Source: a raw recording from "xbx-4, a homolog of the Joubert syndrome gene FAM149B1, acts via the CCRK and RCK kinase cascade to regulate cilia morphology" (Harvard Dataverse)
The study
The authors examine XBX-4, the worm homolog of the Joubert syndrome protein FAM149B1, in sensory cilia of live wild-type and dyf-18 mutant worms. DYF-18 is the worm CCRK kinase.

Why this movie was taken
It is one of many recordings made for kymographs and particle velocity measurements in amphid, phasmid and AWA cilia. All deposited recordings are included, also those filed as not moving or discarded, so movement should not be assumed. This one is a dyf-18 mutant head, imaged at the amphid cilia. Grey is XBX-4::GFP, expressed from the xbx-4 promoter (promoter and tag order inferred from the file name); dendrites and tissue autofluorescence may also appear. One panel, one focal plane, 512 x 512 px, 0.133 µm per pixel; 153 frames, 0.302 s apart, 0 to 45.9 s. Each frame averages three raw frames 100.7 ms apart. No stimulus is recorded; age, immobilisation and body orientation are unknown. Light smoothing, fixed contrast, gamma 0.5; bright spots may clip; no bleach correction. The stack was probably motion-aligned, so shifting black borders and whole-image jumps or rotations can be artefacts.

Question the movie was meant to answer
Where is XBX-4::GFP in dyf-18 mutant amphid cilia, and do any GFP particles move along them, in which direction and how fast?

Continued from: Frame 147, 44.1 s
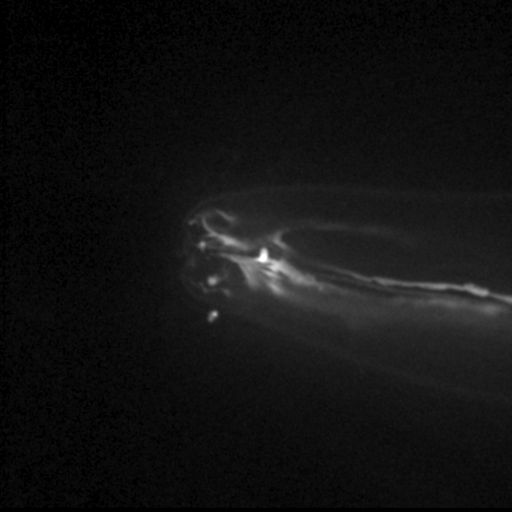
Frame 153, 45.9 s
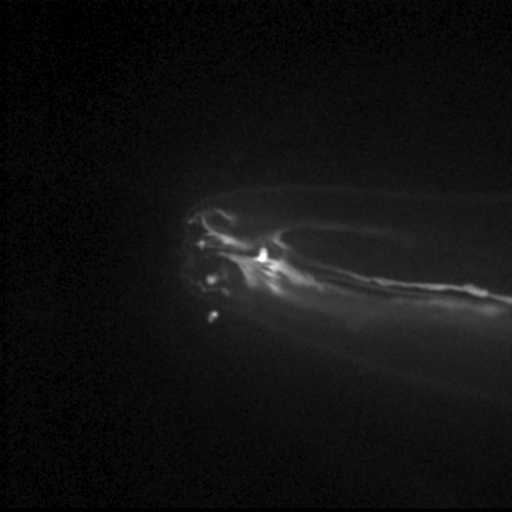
The amphid neurons end the recording with their main XBX-4::GFP pools where they were at the start. Over these last 1.8 s the head settles from its twitch, the dense accumulation, the fan and the dendrite swelling keep their form, and no moving patch can be followed. Their brightness is again close to that of the first frame, so little protein was lost or bleached in 46 s.

The lasting pool is probably bound, confined or in balanced exchange. Its assignment to ciliary bases remains tentative: in other work, loss of the related kinase DYF-5 makes IFT proteins build up within abnormal cilia, so this pool could also lie inside a cilium.

Beside it, a small mobile fraction probably moves forward. Faint patches advanced through the fan several times between 1 and 39 s, mostly at 0.15 to 0.4 µm/s, and nearly always toward the nose. That is slower than most wild-type IFT, so XBX-4 may ride slow, pausing or kinesin-II-driven trains here. The tracks are close to the detection limit, the return direction was not seen, and matched wild-type recordings are needed to judge DYF-18's role.

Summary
Amphid sensory neurons send dendrites to the nose, where cilia sample the environment. From other work, IFT motors build and maintain these cilia, and DYF-18/CCRK helps regulate their length (PMC9391949). In this dyf-18 mutant, XBX-4::GFP fills dendrites, labels a fan of probable dendrite endings and cilia, and forms one dense accumulation about 9–10 µm behind the nose tip, probably near ciliary bases, with a dimmer patch about 2 µm behind it. Weaker signal continues forward for about 6 µm along a probable channel bundle.

From 0 to 45.9 s the main pools stayed in place, so they are probably bound, confined or in balanced exchange, unless they are simply thicker, overlapping volumes. Within the fan, faint patches about 4–6% above their surroundings advanced toward the nose at about 0.15–0.4 µm/s, most clearly at 1–10, 19–26 and 33–37 s. The head twitched and relaxed around 11–13, 36–38 and 42–44 s, with the nose flexing most, and bent slightly at 28–31 s. Until 40.5 s the fan and the swelling dimmed by about 24% and 37% while a spot outside the worm brightened by about 43%; all reversed at 40.8–41.1 s. This is focus drift and refocusing, not loss or delivery of XBX-4, and the recovery shows that bleaching was slight.

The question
The movie answers it in part. XBX-4::GFP lies in dendrites, in the fan and, most densely, in the accumulation, with weaker signal toward the nose. Whether the accumulation sits at ciliary bases, in dendrite endings or inside a cilium is unresolved without a marker. Some XBX-4 probably does move along the fan's processes, in the anterograde direction, slower than the roughly 0.5–1.2 µm/s of most wild-type IFT. Kinesin-II can be this slow in the transition zone (PMC11043347). The forward bias disappears when frame order is scrambled and is absent from the dendrite and the arch. No clear retrograde track was found, and frequent cargo at about 0.7 µm/s carrying 5% of local brightness should have been detected. The tracks remain faint, and focus drift along tilted processes could contribute.

A second dyf-18 recording shows the same forward bias, at about 0.5 µm/s, whereas one wild-type recording shows no such bias. Too few recordings were compared to say that losing DYF-18 causes slow or one-way transport. Fans, dendrite signal and compact bright spots occur in wild type too.

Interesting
First, XBX-4 concentrates in a compact spot although many processes converge there, while nearby cargo seems to creep forward. One neuron may retain more protein, or several endings may overlap. The uneven signal is clear but its cause is uncertain; a transition-zone marker, single-neuron labelling and photobleaching recovery, in mutant and wild type, would separate these.

Second, forward tracks began repeatedly about 7 µm behind the front of the bundle. If that is where these cilia start, the tracks may be trains entering them, slowed by pausing or by a kinesin-II-dominated mix. Confidence in slow forward movement is moderate, in the motor low. Two-colour imaging with OSM-3 or kinesin-II, at a fixed focus, would test it.

Third, the main dendrite has a lasting swelling roughly 28 µm behind the accumulation. It is unlikely to be a moving packet, but could be a varicosity, stalled material or overlapping dendrites. Curved strands and small spots at the nose also carry signal, suggesting XBX-4 in other ciliated endings, although autofluorescence is possible. The paired spot at the head's edge stays still on the slide while the head moves, so it is most likely outside the animal. A membrane marker with optical sections, and a worm without GFP, would test these.

